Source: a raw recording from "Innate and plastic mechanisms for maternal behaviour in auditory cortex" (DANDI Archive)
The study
The authors image calcium in excitatory or inhibitory neurons of the auditory cortex of female mice while playing pure tones, recorded pup distress calls, or calls morphed to be faster or slower. They ask how much of the cortex's sensitivity to pup calls is innate, and how experience with pups and oxytocin shape it.

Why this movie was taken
It samples inhibitory neurons in a pup-experienced virgin female (mouse EV44, C57BL/6, co-housed with a mother and litter), left auditory cortex, in vivo. Prototypical pup calls (most common interval between syllables; the raw file lists calls 71b, j6a and 61f) were played, but sound times are not stored. One grey panel, two-photon; a cell brightens as calcium rises with firing. Indicator, inhibitory subtype and scale are not recorded. The clip lasts 58.62 s (230 frames, about 0.256 s apart), from raw frames 347-580 of 1220, so 0 s is not the start of the recording. Each frame is a running mean of 5 frames (1.3 s), which blurs fast onsets; 1.1 px smoothing, fixed contrast, gamma 0.85, enlarged 1.5-fold. Motion and bleaching are not corrected; fine flickering grain is photon noise. The picture may be rotated or mirrored.

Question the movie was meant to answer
Do inhibitory neurons in the auditory cortex of a pup-experienced virgin change their calcium signal while prototypical pup calls are played, and if so, which cells and how?

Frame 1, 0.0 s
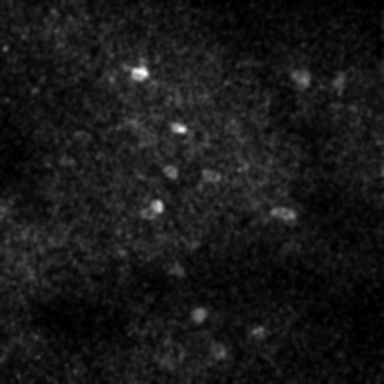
The labelled cells are GABA-releasing interneurons of the auditory cortex, about a dozen somata scattered among unlabelled neurons, most of which would be excitatory. In mouse cortex generally, interneurons are roughly a fifth or less of neurons; sound-driven thalamic and local excitation recruits them, and their GABA limits the size and timing of excitatory responses. When they spike, voltage-gated channels admit calcium, which the indicator binds and reports over a second or so. Co-housing with pups is thought to retune this balance, with oxytocin's help, so that calls become salient; the test here is whether prototypical calls shift these cells' calcium, and in which ones.

At this moment the population is uneven. Two somata are brightest, the larger with a short process emerging from it, and a third bright cell presses against a dimmer neighbour. Several others are faint, and the elongated cell and some dim ones have a darker centre, as expected when indicator fills cytoplasm but is largely kept out of the nucleus. The weak haze between them probably comes from fine dendrites and axons plus out-of-focus cells. One frame cannot separate ongoing firing from high indicator expression, so the bright cells may be active or simply well loaded; only changes from here will tell.

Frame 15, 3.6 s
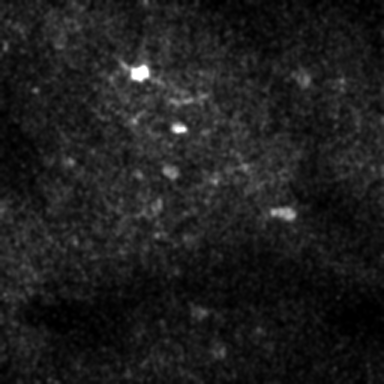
Calcium now rises across the interneurons' fine processes and in the large interneuron together, as a shared excitatory drive would produce. The large soma is steady until about 3.3 s and then jumps by 3.6 s, probably with a burst of spikes. Over the same third of a second the neuropil throughout the upper field brightens by about a third, the cell's process brightens, and a thin curved neurite appears in line with a faint strand leaving the soma. Back-propagating spikes, synaptic calcium in dendrites and firing in other cells' axons could all contribute.

The other somata keep different time. The small bright cell, the elongated one and the bright member of the touching pair all gain calcium in the first 1 to 2 s, the elongated cell masking its darker centre. The pair member then fades steadily from about 1.3 s, as expected when firing stops and pumps clear calcium, while the other two ease off slowly. Dim cells elsewhere fade too, so a slight focus shift could contribute to that fading. Without sound times, none of this can be tied to a call yet.

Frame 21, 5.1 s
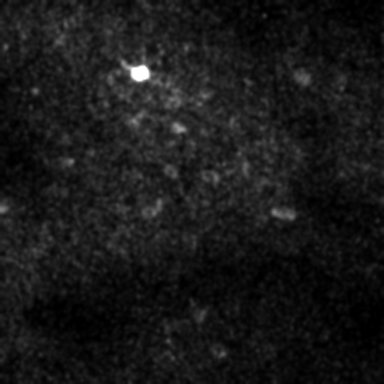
The large interneuron stays at very high calcium while the surrounding neuropil passes through a brief peak. Its soma is saturated throughout, so firing continues or clearance is slow; clipping hides which. The neuropil is brightest at about 4.1 s, nearly half above its level before the rise, and has lost half of that gain by 4.8 s. The curved neurite and a diagonal beaded neurite follow the same course, breaking up by 5.1 s. Thin processes clear calcium faster than a soma, so one shared input could give both time courses.

The small bright cell and the elongated one do the opposite, losing more than half of their signal between about 3.3 and 5 s. Their firing may have stopped, or this pair may be leaving the plane: a neighbouring soma changes from filled to ring-like, as when the plane passes into its nucleus, and another ring-shaped soma replaces the beaded neurite. A change of plane could explain these shape changes, but it would not readily brighten neuropil over most of the field, since labelled processes should be about as dense at the next depth. The neuropil rise is therefore probably calcium.

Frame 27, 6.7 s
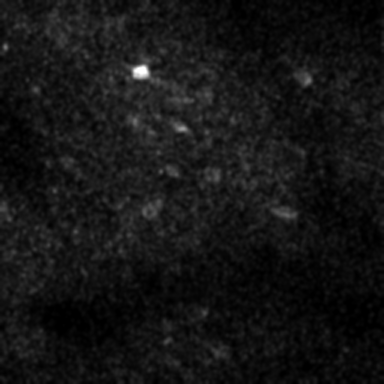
The large interneuron is probably coming down from its burst. Its clipped soma shrinks steadily and by 6.4 to 6.7 s its edge drops below saturation, as expected if spiking has slowed and pumps and buffers are clearing calcium. Its process fades first, nearly gone by 5.9 s. A thin process has more membrane per volume and can extrude calcium faster, but it also leaves a thin focal plane easily. The neuropil is already back near its starting level, so the soma outlasts it by a second or more.

Focus change competes with calcium in this interval, because the tissue slides sideways by about a tenth of a soma's width and other cells alter shape rather than just brightness. The elongated cell thins as it dims, the compact soma nearest the large cell becomes a slanted streak, and a ring-like soma far from the burst loses its outline, while another further in becomes fuller. These are the changes expected when the plane slides through cell bodies, so I would not read them as firing. No other soma shows a clear new calcium rise, so the shared event was carried by the neuropil and, among somata, by this one cell.

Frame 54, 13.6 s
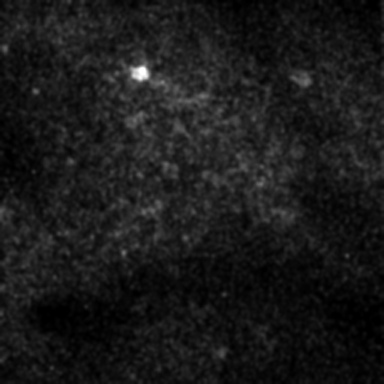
The large interneuron settles onto a lower but still high calcium level, and a second network event then begins. Its soma dims to a bright core by about 10 to 12 s, as expected if spiking slows and calcium is cleared, though it may also keep firing at a low rate or simply be heavily loaded with indicator. A thin process reappears beside it from 9.0 to 11.3 s while the soma is dimming, so the process's earlier loss was probably more focus than fast calcium extrusion.

From about 13.3 s the neuropil rises, by about a third at 13.6 s, after lying flat for some six seconds. The large soma brightens with it and the curved neurite returns. Shared input activating many fine processes would give this combination. The ring-like and elongated somata lose contrast against the brighter surround, and the small cell nearest the large one shows a tapering shape instead of its streak, so a slight change of plane may accompany the event. It would not readily explain a rise spread through so much neuropil.

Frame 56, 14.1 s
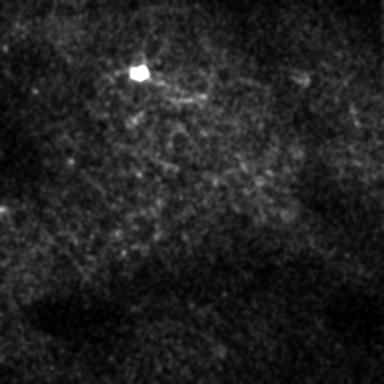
The large interneuron is firing again, together with a strong calcium rise across the neuropil. Its soma climbs from a bright core at 13.6 s to full saturation by 14.1 s, while the neuropil nearly doubles over its level a second earlier. Short processes become visible on several sides of the soma, and one strand runs almost to the curved neurite, making it likelier that this neurite is the cell's own dendrite or axon, perhaps lit by calcium entering with spikes. Many other fine processes and puncta light up with it, including a short, distant neurite.

So wide a rise points to excitation reaching many interneurons' dendrites or axons at once. In striatal cholinergic interneurons, synchronous neuropil signals of this sort reflect collective spiking [PMC6338468]. The tissue shifts sideways very little meanwhile, and the isolated soma does not brighten in proportion, so brighter illumination cannot be the cause. Small depth changes may still explain why the small cell nearby changes outline. The other somata in the plane gain little beyond the haze around them, so the shared response lies in the neuropil and only one soma clearly joins it.

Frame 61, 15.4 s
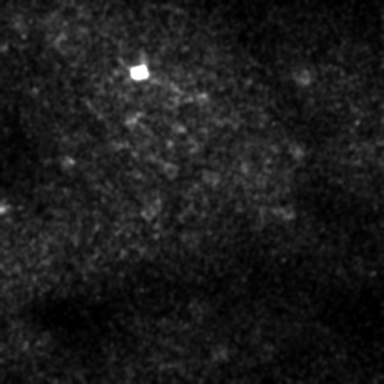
The network event peaks and passes while the large interneuron keeps its calcium high. The neuropil reaches about twice its resting level at 14.3 s and has lost half of that gain by 15.2 s, whereas the soma stays clipped throughout and only looks slightly smaller by 15.4 s. Spiking may be continuing there, or the thicker soma may simply clear calcium more slowly than thin processes; in striatal interneurons too, neuropil signals decay faster than somata [PMC6338468].

A straight strand now joins the soma to the bright end of the curved neurite, most clearly from 14.3 to 15.1 s, so this strand is very probably its own dendrite or axon. The curved piece could be a branch or another cell's fibre meeting it there. Strand and neurite fade with the neuropil, as calcium clearing from fine processes would do.

Some change of depth is probably superimposed. The dark-centred profile breaks into spots, the diagonal neurite gives way to a small ring-shaped soma, and faint somata stand out as the haze around them dims. No other soma shows a convincing calcium rise of its own.

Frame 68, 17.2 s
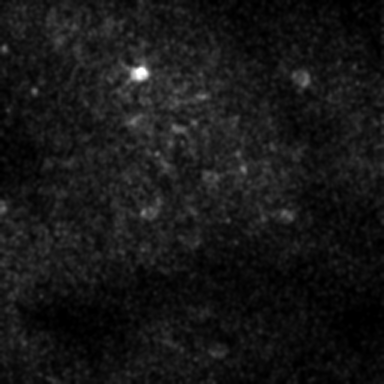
The large interneuron is probably coming down from its second rise. Its soma stays clipped but shrinks through 16.4 s, then falls to a bright core with a dimmer rim by 17.2 s, about 3 s after it saturated. Fewer spikes, with pumps clearing calcium, would produce this. One short process on the soma stays visible while the soma dims, so the cell has not simply left the plane. The neuropil is close to its resting level from about 16 s, so this soma is the last part of the response to subside.

Depth is still changing slightly. The strand toward the curved neurite is lost by about 16 s, which calcium clearance could also explain, and a small ring-shaped soma gives way to a streak and spots. Meanwhile, the isolated soma far from the large cell gains a rim around a darker centre, as do others more faintly. That pattern fits a plane now crossing their nuclei better than new firing, which should fill the cytoplasm more brightly. Part of the large cell's decline may therefore also be optical.

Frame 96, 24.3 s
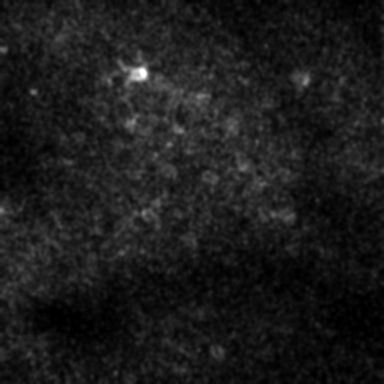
The interneuron network is quiet for about six seconds and then begins a third, weaker event. From 18.4 to 23.0 s the large soma holds a lower, uneven level, bright on one side. That is probably residual calcium, low-rate firing or simply heavy indicator loading, since it never falls to its neighbours' level. By 24.3 s its core brightens and short processes stand out on several sides, while the neuropil rises by roughly 40% and several fine processes appear. The soma and neuropil start within a fraction of a second of each other, too close to order under the 1.3 s average.

The tissue makes a small sideways step at about 23.3 s, just before the rise, and the isolated soma and the ring-shaped cell deeper in the group lose their clean outlines. Movement may therefore accompany the event, but a step well under a tenth of a soma's width would not lift the neuropil across the field.

The three events come about ten seconds apart. Regular playback could pace that, directly or through arousal or a movement the sound provokes; without sound times, this remains an inference.

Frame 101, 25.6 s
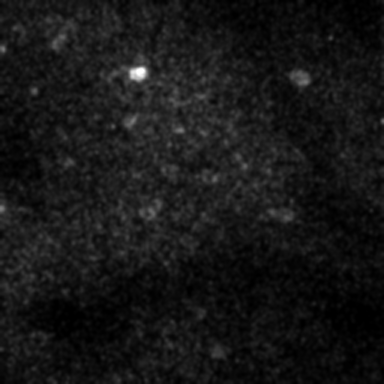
The third event is real but weaker, in the large interneuron and in the neuropil alike. The bright core spreads to fill most of the soma by about 25.1 s, saturating only in part, then tightens slightly by 25.6 s. Fewer spikes than before would give this, and slow clearance would hold the soma up while its short processes fade from about 24.8 s.

The neuropil peaks at 24.6 s, half above its resting level, and has lost half of that gain by 25.4 s, as expected when shared input stops and thin processes clear their calcium. That the soma and the neuropil are both weaker suggests that the drive varies from one event to the next and that both receive it.

Small changes of outline go with the decline: the isolated soma regains its oval shape and faint rim, and a slanted profile below the large cell sharpens. A slight return in depth could do this, though a dimmer surround alone also makes outlines clearer. No other soma fills with calcium, so the response again shows in the neuropil and one cell body.

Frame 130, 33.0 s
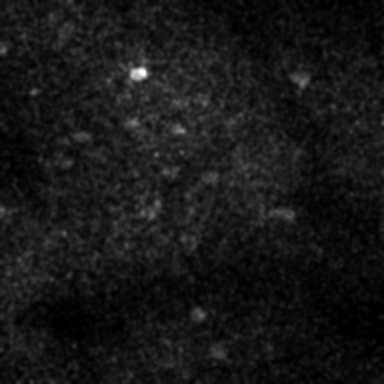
The large interneuron stays at its intermediate calcium level for more than seven seconds, and the neuropil stays low with it: the soma dims a little by 26.9 s, then wavers without saturating. Sparse firing, slow clearance or heavy indicator loading could sustain this, but nothing here resembles the earlier events.

The best candidate for new activity is the small cell that was bright at the start of the movie. It brightens between 25.6 and 26.9 s, holds until about 28.4 s and eases off by about 31 s, as a brief run of spikes would produce. However, it also widens into a wedge while a slanted profile near the large cell fades, which suggests a depth change, so I hold this loosely.

Two faint somata further in strengthen and weaken together, visible near 28 to 29 s, weaker at 30.5 s and back by 31.7 s. Shared input could do this, but the ring-shaped cell shows its dark nucleus most cleanly when they weaken, favouring tissue movement. A distant soma brightens gradually from about 30.7 s to 33.0 s, too slowly for a single burst and with no partner to identify it as a response.

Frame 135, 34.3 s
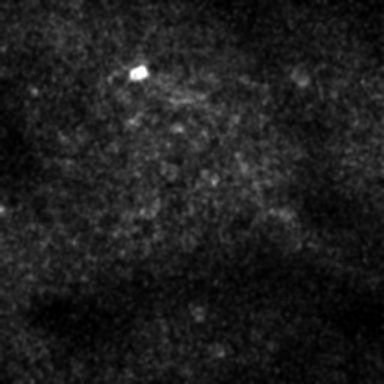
A fourth network event begins: the neuropil starts to rise from about 33.8 s and the large interneuron follows within a fraction of a second, its soma filling to saturation by 34.3 s as short processes appear around it. By then the neuropil is more than a third brighter, and a streaky band of neurites emerges beside the cell. Synaptic input shared by many fine processes, recruiting this one soma, would give that sequence, although the lead is shorter than the averaging can resolve.

Several somata change outline too. The isolated soma breaks from a filled profile into spots, the elongated cell blurs, the distant soma rounds from a wedge into a faint ring, and a soma deeper in the group becomes uneven with one bright spot. A slight movement may add to this, but bright fibres crossing in front of dim cells would also break up their outlines, and none of them shows the filling expected of strong firing.

This is the fourth event about ten seconds apart. Such regularity is easier to explain by playback than by the mouse's own timing, though sound could act by way of a startle or arousal as well as through hearing itself.

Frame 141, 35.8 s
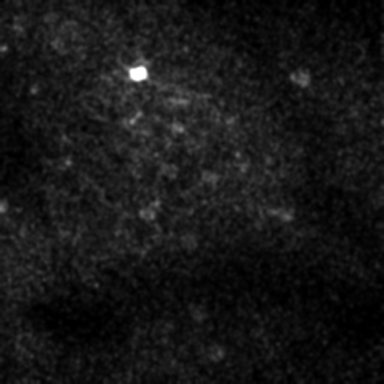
The large interneuron holds very high calcium after the shared event has peaked. Its soma stays clipped throughout and shrinks only slightly by 35.8 s, while the neuropil peaks at about 34.8 s, nearly 60% above its resting level, and has lost half of that gain by 35.4 s. A burst leaving lasting calcium in a thick soma, with quick clearance from thin processes, explains both. The isolated soma regains its fuller profile as the neuropil dims, which may be a small return in depth or simply a clearer view.

A strand again links this soma to one of two nearly parallel neurites, clearest from 34.6 to 35.3 s, so it is probably the cell's own process; the second neurite has no visible connection. These fibres light up near the place of the earlier curved neurite and fade with the neuropil, as calcium-filled processes should if the same input recruits them each time. A deeper cell loses its bright spot and becomes a dim, even soma, more like a fibre passing over it or a depth change than firing. The other somata do not join clearly.

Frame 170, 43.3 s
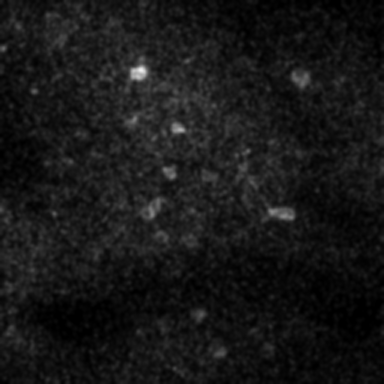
The large interneuron comes down from its burst. Its soma drops out of saturation between about 37.1 and 38.4 s and then holds an intermediate level, with a darker centre showing at 40.7 s. That is probably its indicator-poor nucleus, previously hidden by clipping, so the cell is still near the plane and falling calcium explains much of the dimming. The plateau again fits sparse firing, residual calcium or heavy loading.

The newer change is shared. From 42.0 to 43.3 s the small cell below the large one, a soma deeper in the group, the elongated cell and, more weakly, a distant soma all brighten, without a matching rise in the neuropil or the large cell. Common excitation could do this, making it the best candidate so far for a multi-cell response. However, the elongated cell gains a crisp rim around a dark centre, and the ring-shaped cell merges with an elongated profile beside it, so tissue movement bringing these bodies into focus is more likely.

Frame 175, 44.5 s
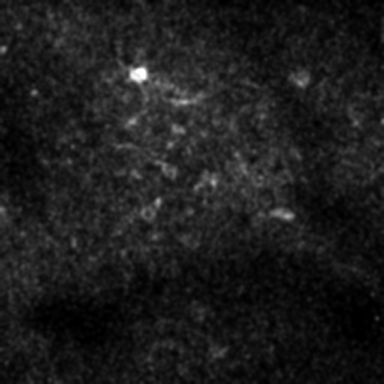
A fifth network event starts: the large interneuron and the neuropil rise together from about 44.0 s, the soma saturating by 44.5 s. The curved neurite lights at much the same time, and a second thin process now arcs from the soma toward the slanted profile below, probably one of its dendrites. Calcium entering with synaptic input and spikes could light all of these, and beaded fibres and puncta brighten widely through the rest of the field.

The other cell bodies do not join in. The small cell below dims, the elongated cell loses its dark centre and the faint distant somata weaken, so the brightening they shared at 43.3 s belongs to a different process from this event, either a passing depth or activity that ended before it. A deeper soma gains a thin process without filling, and its neighbour breaks into bright spots, more like fibres lighting up across them than firing of their own.

The spacing stays near ten seconds for a fifth time, which is hard to explain by spontaneous movement. Regular playback is the likelier pacemaker, but activity driven by hearing and activity driven by a sound-triggered movement or arousal remain inseparable here.

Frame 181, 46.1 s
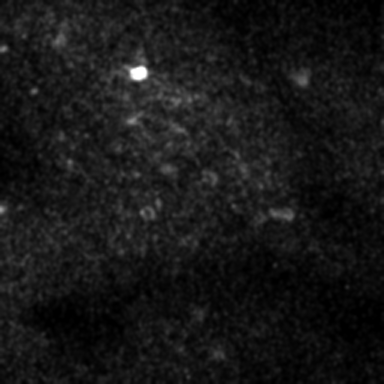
The large interneuron reaches and holds very high calcium. Its soma is fully saturated from 44.8 s and barely shrinks by 46.1 s, so it probably fired a strong burst whose calcium is still being cleared, or is still spiking.

The neuropil and curved neurite run a faster course: they peak near 45.1 s, the neuropil nearly 60% above its resting level, and have lost half of that gain by about 45.7 s. With a 1.3 s running mean, the underlying event lasts perhaps a second or less. Brief input with quick calcium clearance from thin processes fits this, and in other interneuron populations the neuropil also decays faster than the somata [PMC6338468]. A short tissue displacement alone would swap one set of fibres for another rather than brighten nearly the whole field. The process toward the slanted profile fades with the rest.

Cell outlines then clear. The ring-shaped soma sharpens around its nucleus, a deeper soma loses its process and becomes a dim oval, and its spotted neighbour becomes a ring. A small return in depth may add to this, but fading of the bright fibres over them would look the same. No other soma shows convincing recruitment.

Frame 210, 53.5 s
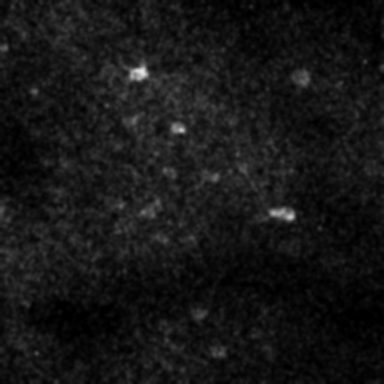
The large interneuron comes down from its burst: its soma leaves saturation between about 47.4 and 49.7 s, then holds the familiar intermediate level with short processes still visible.

Two other interneurons now brighten strongly outside the ten-second events. They are the small cell and the elongated cell, the same pair that gained calcium in the first two seconds. The elongated cell climbs from about 48.5 s and the small one sharply from 49.7 s; both peak near 51.2 s and then lose only part of the gain by 53.5 s. The elongated cell keeps its shape as it brightens, so spiking with slower clearance is plausible, and a common input could recruit both.

Movement remains a serious competitor. A deeper soma, the bright member of the touching pair and a distant soma rise at about the same time, some gaining rims around dark nuclei, and all follow a slow sideways drift of the tissue, as cells at one depth would when it returns to the plane. The large cell and neuropil do not rise with them. This is therefore either a slower, separate activity in a subset of cells or their return to focus, and it does not follow the cycle of the large cell.

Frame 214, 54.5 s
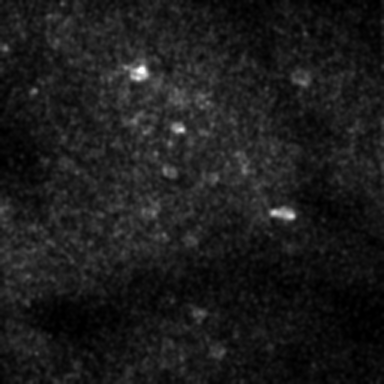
A sixth network event begins, again about ten seconds after the last. The neuropil brightens from about 54.0 s, and the large interneuron from about 54.3 s, mainly on one side and without yet saturating fully, while a short process stands out beside it. Shared input reaching many processes and then driving this cell would give that order, though the gap of a fraction of a second is at the limit of what the averaging allows.

The small and elongated cells, still bright from their earlier rise, gain a little more at 54.5 s. Part of that is the brighter haze around them, so it is weak evidence that they join.

The tissue hardly shifts sideways here. A thin strand running toward the elongated cell is clearest at 53.8 to 54.0 s, then gives way to spots, while a dim soma in the deeper group gains a cleaner oval outline and its neighbour fades. The isolated soma becomes more ring-like, as if its nucleus were now in the plane, so a small depth change is possible. The recurring timing strengthens the case for an external pacemaker such as playback.

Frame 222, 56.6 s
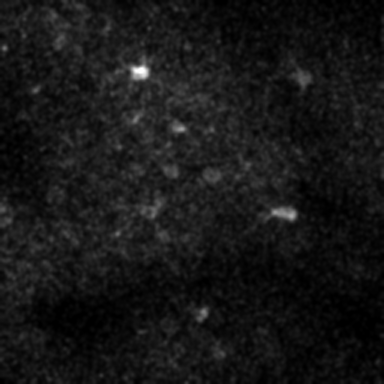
The sixth event peaks, and the large interneuron responds less strongly than in its best bursts. Its soma saturates only in its central part at 55.3 to 55.5 s and is already shrinking by 56.6 s, so fewer spikes probably occurred and their calcium is being cleared. The neuropil and fine neurites peak at about 55.0 s, roughly half above their resting level, and have largely faded by 56.3 s, the same faster course as in the earlier events. Shared input with quick clearance from thin processes explains this best.

The small cell below does the opposite, dimming by 55.3 s and partly recovering by 56.6 s. Inhibition from a neighbour could briefly silence it, and interneurons do inhibit one another, but a small depth change or the end of its own activity would look the same. The elongated cell also dims, then shows a thin process at one end, while a deeper soma resolves into a ring around its nucleus. From about 56.3 s the tissue begins to slide sideways, so the last of these changes are partly movement.

The large cell remains the only cell body that rises convincingly with every event.

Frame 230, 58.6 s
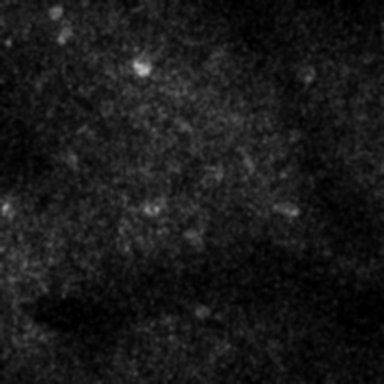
The large interneuron comes down from its sixth rise while the tissue moves bodily. Its soma leaves saturation by about 57.3 to 57.6 s and reaches an uneven, intermediate level by 58.6 s, roughly the two to three seconds taken before. Slower spiking and calcium clearance would do this, but part of the fall may be optical.

The somata shift together sideways by about 40% of a soma's width. The small cell below shrinks to a faint streak, the ring-shaped soma and its neighbour break up by 57.3 s, and the elongated and isolated cells dim. Meanwhile two somata beyond the large cell emerge, one at the field's edge brightens, and a deeper cell resolves into paired spots. Cells vanishing as others appear fits a changing plane better than inhibition of some and recruitment of others. This plain movement leaves the neuropil almost unchanged, so movement of the plane does not produce the neuropil rises seen earlier.

Over the minute, the neuropil and one interneuron rise together six times, every 10.2 s. That is a shared calcium response, very probably paced by playback, although without sound times hearing cannot be separated from sound-triggered arousal or movement.

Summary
Cortical interneurons fire when thalamic and local excitation reaches them, and their GABA limits excitatory responses. Spikes and synaptic input admit calcium that the indicator reports, and pumps clear it over the next seconds. Here a shared calcium event recurred every 10.2 s. The neuropil, which is the labelled dendrites and axons plus out-of-focus cells, peaked near 4.1, 14.3, 24.6, 34.8, 45.1 and 55.0 s. It rose by about half each time, and doubled at 14.3 s. One large interneuron rose with it at all six events, strongly at four and more weakly near 24.6 and 55.3 s, and outlasted the neuropil by up to about a second or more before returning to an intermediate level. The same fine processes tended to light up at each event, including a strand that probably belongs to this cell.

Other somata did not rise clearly with these events. The small and elongated cells brightened together at 0 to 2 s, near 43 s and near 51 s, out of step with the cycle, together with several other cells, so slow focus drift competes with firing. The last two seconds are mostly a sideways movement of the tissue.

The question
Yes, interneuron calcium signals change, in two forms: a brief rise across the neuropil and a longer one in the large cell. Movement is a poor explanation for the neuropil. The tissue shifted sideways by only a few percent of a soma's width around most events, nearly the whole field brightened, the isolated soma did not brighten in proportion, and the real movement at the end hardly changed the neuropil. Playback is very probably the pacemaker: in a second recording of prototypical calls from this mouse the neuropil also rises about every 10.2 s, at the same point of the cycle counted from the start of recording, which spontaneous behaviour would not produce. That recording also has rises off the cycle. One other experienced virgin shows a weaker rhythm, and two other animals none that is clear, so the response is not universal. Without sound times, a response to the call cannot be separated from sound-triggered arousal or movement. There is no convincing suppression, and nothing here shows an effect of pup experience.

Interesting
1. The shared response lies in the neuropil and one cell body, while most somata in the plane stay flat. Many interneurons may receive the input without spiking much, or responsive cells may lie outside this plane. In striatal cholinergic interneurons, neuropil signals reflect collective spiking [PMC6338468]. I am confident of the difference, less so of its cause. Volumetric imaging of the same field with stored sound times would separate these.

2. The size of the event varies: the neuropil gain is largest at 14.3 s, and the large cell is weakest near 24.6 and 55.3 s. Different calls, brain state or adaptation could each do this. My confidence in any one is low. Sorting events by call identity and by running or pupil size would test them.

3. The large interneuron never falls to its neighbours' brightness between events, and its calcium outlasts the neuropil's. It may fire tonically, clear calcium slowly, or carry more indicator, perhaps as a distinct interneuron subtype. The difference is clear, its cause unknown. Targeted electrical recording during imaging, followed by subtype staining, would distinguish these.

